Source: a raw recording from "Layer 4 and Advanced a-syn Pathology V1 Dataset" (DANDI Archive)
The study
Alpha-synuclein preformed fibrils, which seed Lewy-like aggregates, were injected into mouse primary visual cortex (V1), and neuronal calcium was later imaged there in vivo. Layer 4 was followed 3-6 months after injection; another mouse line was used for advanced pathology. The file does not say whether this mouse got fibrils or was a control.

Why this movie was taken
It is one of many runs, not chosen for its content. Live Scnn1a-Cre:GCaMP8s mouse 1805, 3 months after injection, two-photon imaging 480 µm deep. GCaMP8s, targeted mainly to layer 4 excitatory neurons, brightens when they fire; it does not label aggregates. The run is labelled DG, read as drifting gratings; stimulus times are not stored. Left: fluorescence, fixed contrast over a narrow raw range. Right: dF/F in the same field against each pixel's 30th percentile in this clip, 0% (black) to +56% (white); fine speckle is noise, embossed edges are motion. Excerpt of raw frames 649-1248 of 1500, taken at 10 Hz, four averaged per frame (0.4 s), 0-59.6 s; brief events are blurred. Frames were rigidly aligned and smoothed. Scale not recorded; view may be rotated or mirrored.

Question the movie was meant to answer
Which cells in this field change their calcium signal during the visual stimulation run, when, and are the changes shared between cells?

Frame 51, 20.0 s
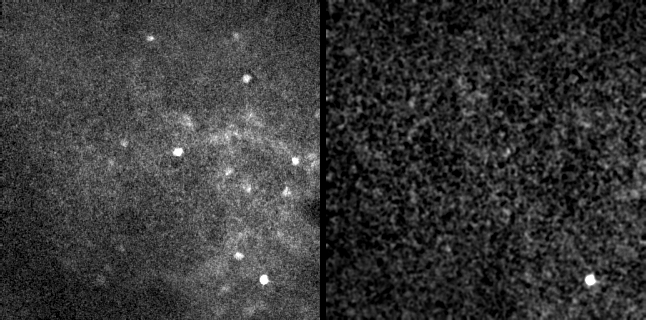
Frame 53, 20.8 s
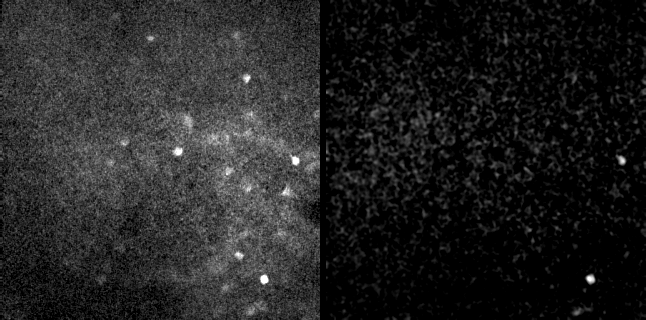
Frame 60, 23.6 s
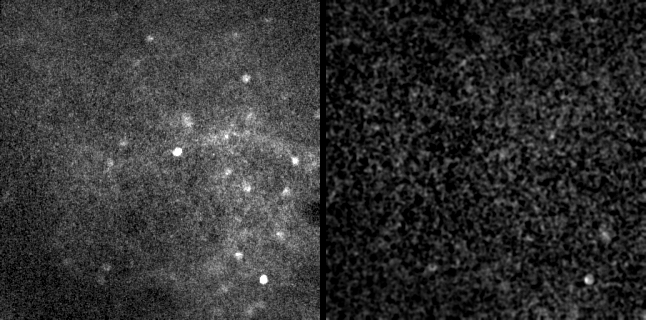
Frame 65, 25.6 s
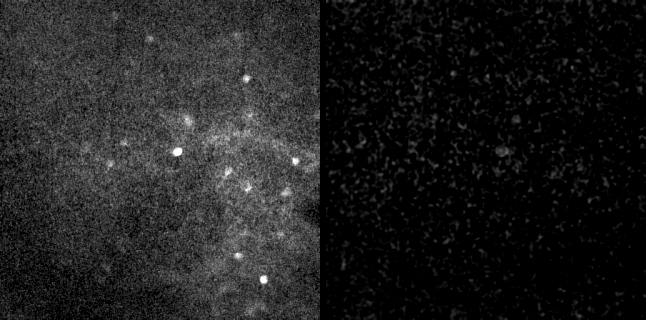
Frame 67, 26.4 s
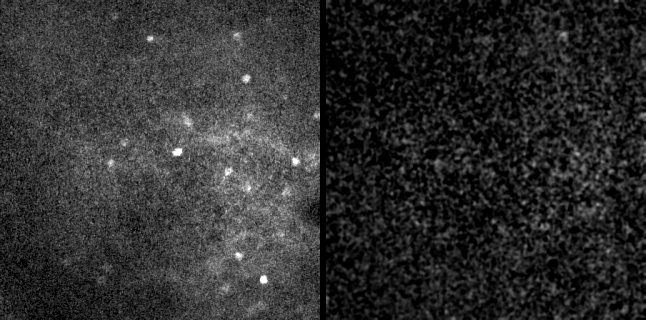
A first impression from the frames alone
One layer 4 neuron rises about every 4 s for five successive cycles, with declining strength. Seen: this soma is raised at 16.0-16.4 s, saturates at 20.0-20.4 s, stands out as a whole round cell body at 23.6 s, rises again from 27.6 s, and is still modestly raised with its neighbour at 31.6-32.0 s. It is near baseline at 18.8, 22.4 and 24.0 s, though the last two rises are not cleanly separated. The first four spacings are all near 4 s, matching the weak 4 s background rhythm, yet the 20.0 s response is far above its surroundings. The notes read these as separate bursts and found no common somatic rhythm. Inference: the cell may respond on every stimulus cycle, with gain changing or adapting after 20 s. An onset/offset or weakly tuned response would fit better than a narrow direction preference. An intrinsic slow oscillation is an alternative. The later, weaker rises could be rhythmic focus change.

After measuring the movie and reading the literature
Cell fires in step with four-second rhythm
One cell in the mouse's visual cortex brightens about every 4 seconds through the minute, usually weakly and sometimes strongly; about 80 of 312 cells in five visual-stimulation recordings share this rhythm but none of 51 do in one recording without stimulation, so it is probably an ordinary visual response.

What cannot be tested comes first: the files hold no stimulus times, grating identities or running data, so a link to the gratings is inferred.

A cell body in layer 4-depth visual cortex does what the first reader saw, and more. The raw image is clipped there, so I used the dF/F panel. It rises at 16.0-16.4, 20.0, 23.6, 27.6 and 32.0 s, to about 55, 56, 34, 32 and 29%; the first two hit the display ceiling and the last is irregular. The five cycles are a stretch of a longer rhythm. Weaker rises recur near every 4 s before and after, and in-phase signal exceeds anti-phase signal in 15 of 15 cycles, which no surrogate of 5,000 matched. The phase is the same before, within and after the window. There is no progressive adaptation: weak cycles come both before and after the strong ones.

Motion is a real concern. Some weak peaks are lopsided when the image shifts by a fraction of a pixel; the weakest cycles, near 36 and 52 s, are within off-phase noise in the dimmest-half measure; a harsh regression makes the late rises non-significant (p=0.195) and a noisy halo measure finds nothing. Yet the 4 s map fills the soma, and the rhythm survives motion-only regression and the dimmest-half measure, while the brightest neighbour lacks it. The rhythm is sound; single weak peaks are not.

Contrary to the reader's notes, the rhythm is shared: 9 of 30 somata here and 80 of 312 over five grating-labelled runs in three mice, against 0 of 51 in one spontaneous run from another mouse. Adding this cell's late weak waveform to those 51 traces was detected in 50, so that null is informative. Shared image processing did not create it there.

Phase relative to recording start gives weaker support. Neuropil aligns in the four 3-month grating runs (p=0.014), but not when the 5-month run is included (p=0.22); soma phases align modestly (p=0.035).

I therefore favour a visual response to a roughly 4 s stimulus cycle. Why cycles at 0, 16 and 20 s are strong is unknown; preferred gratings and arousal are ordinary options. The nearest paper opened reports strong layer 4 grating responses with lower orientation selectivity; locomotion is known to change such responses. What remains new is only one cell's uneven strength. No paper on this dataset was found, and with treatment unknown nothing here bears on synuclein.

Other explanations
Intrinsic slow oscillation: 5%. For: regular rhythm; phase alignment across all five runs is not significant for neuropil (p=0.22). Against: the same 4.0 s period in 5 DG runs from three mice, 0/51 spontaneous somata.
Motion or focus rhythm: 4% as the whole cause; perhaps 30% as contributor to single weak peaks. For: lopsided weak peaks, harsh regression p=0.195 after 33 s. Against: filled soma map, motion-only regression, dimmest half, neighbour without rhythm. Axial motion not measured directly.
Screen light leak, neuropil bleed-through or processing: 3% for this soma. For: the background also carries 4 s (p<0.001). Against: soma-shaped map, annulus subtraction.
Within the visual explanation, progressive adaptation: about 10%. Against: weak cycles also precede the strong ones. Preferred gratings and arousal gain cannot be separated.

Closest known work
Nearest: PMC7092962 (opened, passages): two-photon imaging of mouse V1 with gratings; responsive fraction and amplitude rise, and orientation selectivity falls, from layer 2/3 to layer 4. Same: cells at layer 4 depth driven by gratings. Differs: known stimuli, no synuclein context. Left as new: only this cell's unexplained strong/weak cycle pattern.
PMC5030095 (opened, passages): locomotion raises excitatory grating responses (0.12 versus 0.07 dF/F), with similar modulation in layer 4. Same: variable visual gain. Differs: locomotion measured there.
PMC6971207 (opened, passages): Scnn1a-Cre layer 4 responses to phase-reversing gratings with within-session adaptation to familiar stimuli. Same line and layer; differs: phase reversals; no progressive adaptation here.
PMC8643497 (opened, passages): in vivo calcium imaging after striatal synuclein seeding, window near 1 mm caudal and 3 mm lateral of bregma; no grating protocol in the passages read.
PMC9072422 (search entry only): ON/OFF domains in mouse V1; an untested lead for the phase groups.

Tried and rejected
Left-panel soma intensity: clipped. Left-panel halo: no 4 s signal (p=0.77) but noisy. Harsh regression also removes background that itself carries 4 s; reported because it weakens the late result. Repeated frames: none in any movie. Repeating 16 s or 32 s order in peak heights: none by inspection. Neuropil phase alignment over all five DG runs: not significant. 'No common somatic rhythm': rejected.
Could processing create it? Frame averaging (0.4 s), rigid alignment and the 30th-percentile baseline are common to all movies and yielded 0/51 in the spontaneous run. The zero clip can turn motion into false positive rises and the 56% ceiling hides strong-peak sizes. The 60 s excerpt limits period resolution and cannot show whether the pattern continues.

